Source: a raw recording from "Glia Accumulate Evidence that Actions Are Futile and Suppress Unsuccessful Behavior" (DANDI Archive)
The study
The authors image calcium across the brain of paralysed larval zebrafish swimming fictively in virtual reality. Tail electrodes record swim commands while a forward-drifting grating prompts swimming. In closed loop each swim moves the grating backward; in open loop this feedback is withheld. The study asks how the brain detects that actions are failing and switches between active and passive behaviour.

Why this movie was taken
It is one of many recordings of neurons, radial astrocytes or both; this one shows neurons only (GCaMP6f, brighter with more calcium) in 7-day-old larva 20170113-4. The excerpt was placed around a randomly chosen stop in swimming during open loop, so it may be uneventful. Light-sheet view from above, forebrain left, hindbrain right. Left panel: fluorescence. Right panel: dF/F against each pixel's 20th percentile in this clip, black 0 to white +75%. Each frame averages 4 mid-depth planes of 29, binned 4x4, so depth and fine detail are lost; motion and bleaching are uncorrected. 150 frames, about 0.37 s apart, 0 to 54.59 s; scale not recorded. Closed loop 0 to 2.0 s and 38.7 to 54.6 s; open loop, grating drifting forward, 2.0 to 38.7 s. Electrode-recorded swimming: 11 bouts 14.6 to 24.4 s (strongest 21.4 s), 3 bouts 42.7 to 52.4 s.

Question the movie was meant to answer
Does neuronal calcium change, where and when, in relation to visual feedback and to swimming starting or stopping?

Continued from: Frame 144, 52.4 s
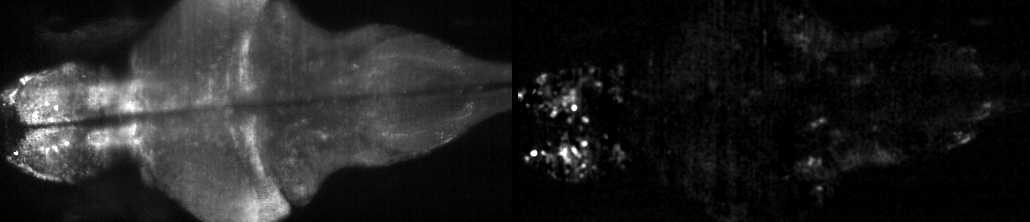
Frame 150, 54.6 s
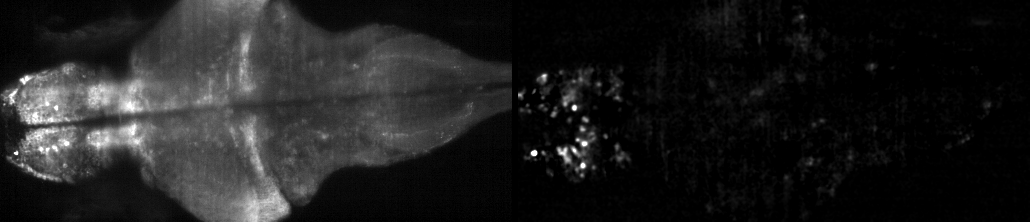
The last bout, at 52.4 s, barely engages the swim circuit, which ends the clip near its pre-swim quiet. A small midbrain group beside the midline brightens at 52.8 s, stays faintly active to 53.5 s and then fades, a timing that fits a brief swim-related calcium response. The caudal hindbrain bands reach only 5 to 7% at 52.8 s, hardly above resting fluctuation, and are back at baseline within about a second. A single weak bout probably leaves too little calcium to sum as it did in open loop, though restored feedback could also limit drive.

The groups behind the tectum stay slightly raised at 52.8 s and fade by 53.1 s, close to the bout, so a weak swim-related response is possible. The lateral hindbrain pair keeps fluctuating in step, dipping at 53.1 s, rising until 53.9 s and then falling, its usual spontaneous rhythm. The anterior hindbrain group dims from 52.8 s, and the caudal-lateral edges are nearly at baseline by 54.6 s.

Telencephalic neurons stay active. Near the midline, one small cell brightens from 53.1 s and dims by 54.6 s, while its neighbour climbs steadily. Such cell-by-cell turnover, with most bright cells unchanged, again suggests local spontaneous firing rather than a shared swim signal.

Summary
The zebrafish brain turns visual drift into swim commands: premotor cells in the midbrain and hindbrain drive descending axons to the spinal cord, and GCaMP6f reports their calcium with a lag. The fish began passive, its midbrain and hindbrain settling to quiet by 4.4 s, and 2.0 to 14.6 s of uncorrected drift evoked no clear build-up. Swimming started at 14.6 s and the caudal bands responded at once, then rose and fell, probably with bouts. Paramedian hindbrain, anterior hindbrain and midline midbrain groups climbed from about 15 s to a shared peak near 24.5 s, past the strongest bout at 21.4 s. Paired lateral hindbrain patches did the opposite: they dipped with each band pulse, stayed mostly below baseline from 20.5 to 24.5 s, and jumped to 12 to 17% at 24.9 s, just after the last bout. From then the bands halved in under a second, caudal paramedian cells in about one, and the midbrain group in about two and a half, while the lateral patches stayed raised until about 33 s. Feedback returned at 38.7 s without a clear response, and three later bouts engaged the circuit only weakly. Telencephalic neurons turned over throughout, largely independently of swimming.

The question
Yes for swimming, only partly for feedback. Calcium builds in the midline midbrain, paramedian hindbrain and caudal bands during open-loop bouts (15 to 24.5 s) and decays after they end (24.9 to 33.7 s). The lateral hindbrain falls during strong swimming and rises on both sides at the stop. It matches the lateral medulla neurons that suppress swimming in other work (PMC12265949, PMC12889612), but cell type and effect are not shown, and the jump follows the last bout too closely to tell cause from release. Neither feedback switch evokes a clear response, but no swim occurs near either, so the loss or return of feedback went untested at those moments. Small closed-loop pulses (42.9 and 47.7 s) could reflect restored feedback or simply fewer, weaker bouts. One clip cannot separate motor command, effort and accumulated failure.

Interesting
1. The lateral hindbrain opposes the swim command on both sides, even in its small fluctuations at rest, and stays active for about nine seconds after the stop. Other fish of this dataset show a rise there after swimming stops. I am confident in the pattern, moderately in its identity as the lateral medulla brake. It had faded before the fish swam again, so other mechanisms may prolong passivity. Labelling GABAergic cells, imaging faster and silencing the patches at the stop would test this.

2. The midline midbrain group starts to fall with the caudal bands but takes about nine seconds to reach baseline. It may lie in the nucleus of the medial longitudinal fasciculus and hold a fading swim drive. The slow decay is clear; persistent firing is only moderately likely. Spinal backfills would identify the cells, and voltage imaging would separate firing from slow calcium clearance.

3. Paramedian hindbrain activity starts mainly on one side (19.1 s), then grows on the other (20.5 to 23.8 s). Turning bias or progressive recruitment could explain this. The change is visible, its meaning uncertain. Left and right electrode recordings, compared with single-cell activity over many series, would test it.

4. Rostral telencephalic neurons burst on both sides at 31.5 and 45.8 s, in both feedback conditions. This could be an internal state rhythm or shared neuromodulatory input. I am confident in the bursts, not in their cause. Longer recordings without visual stimuli, then silencing candidate inputs, would test this.

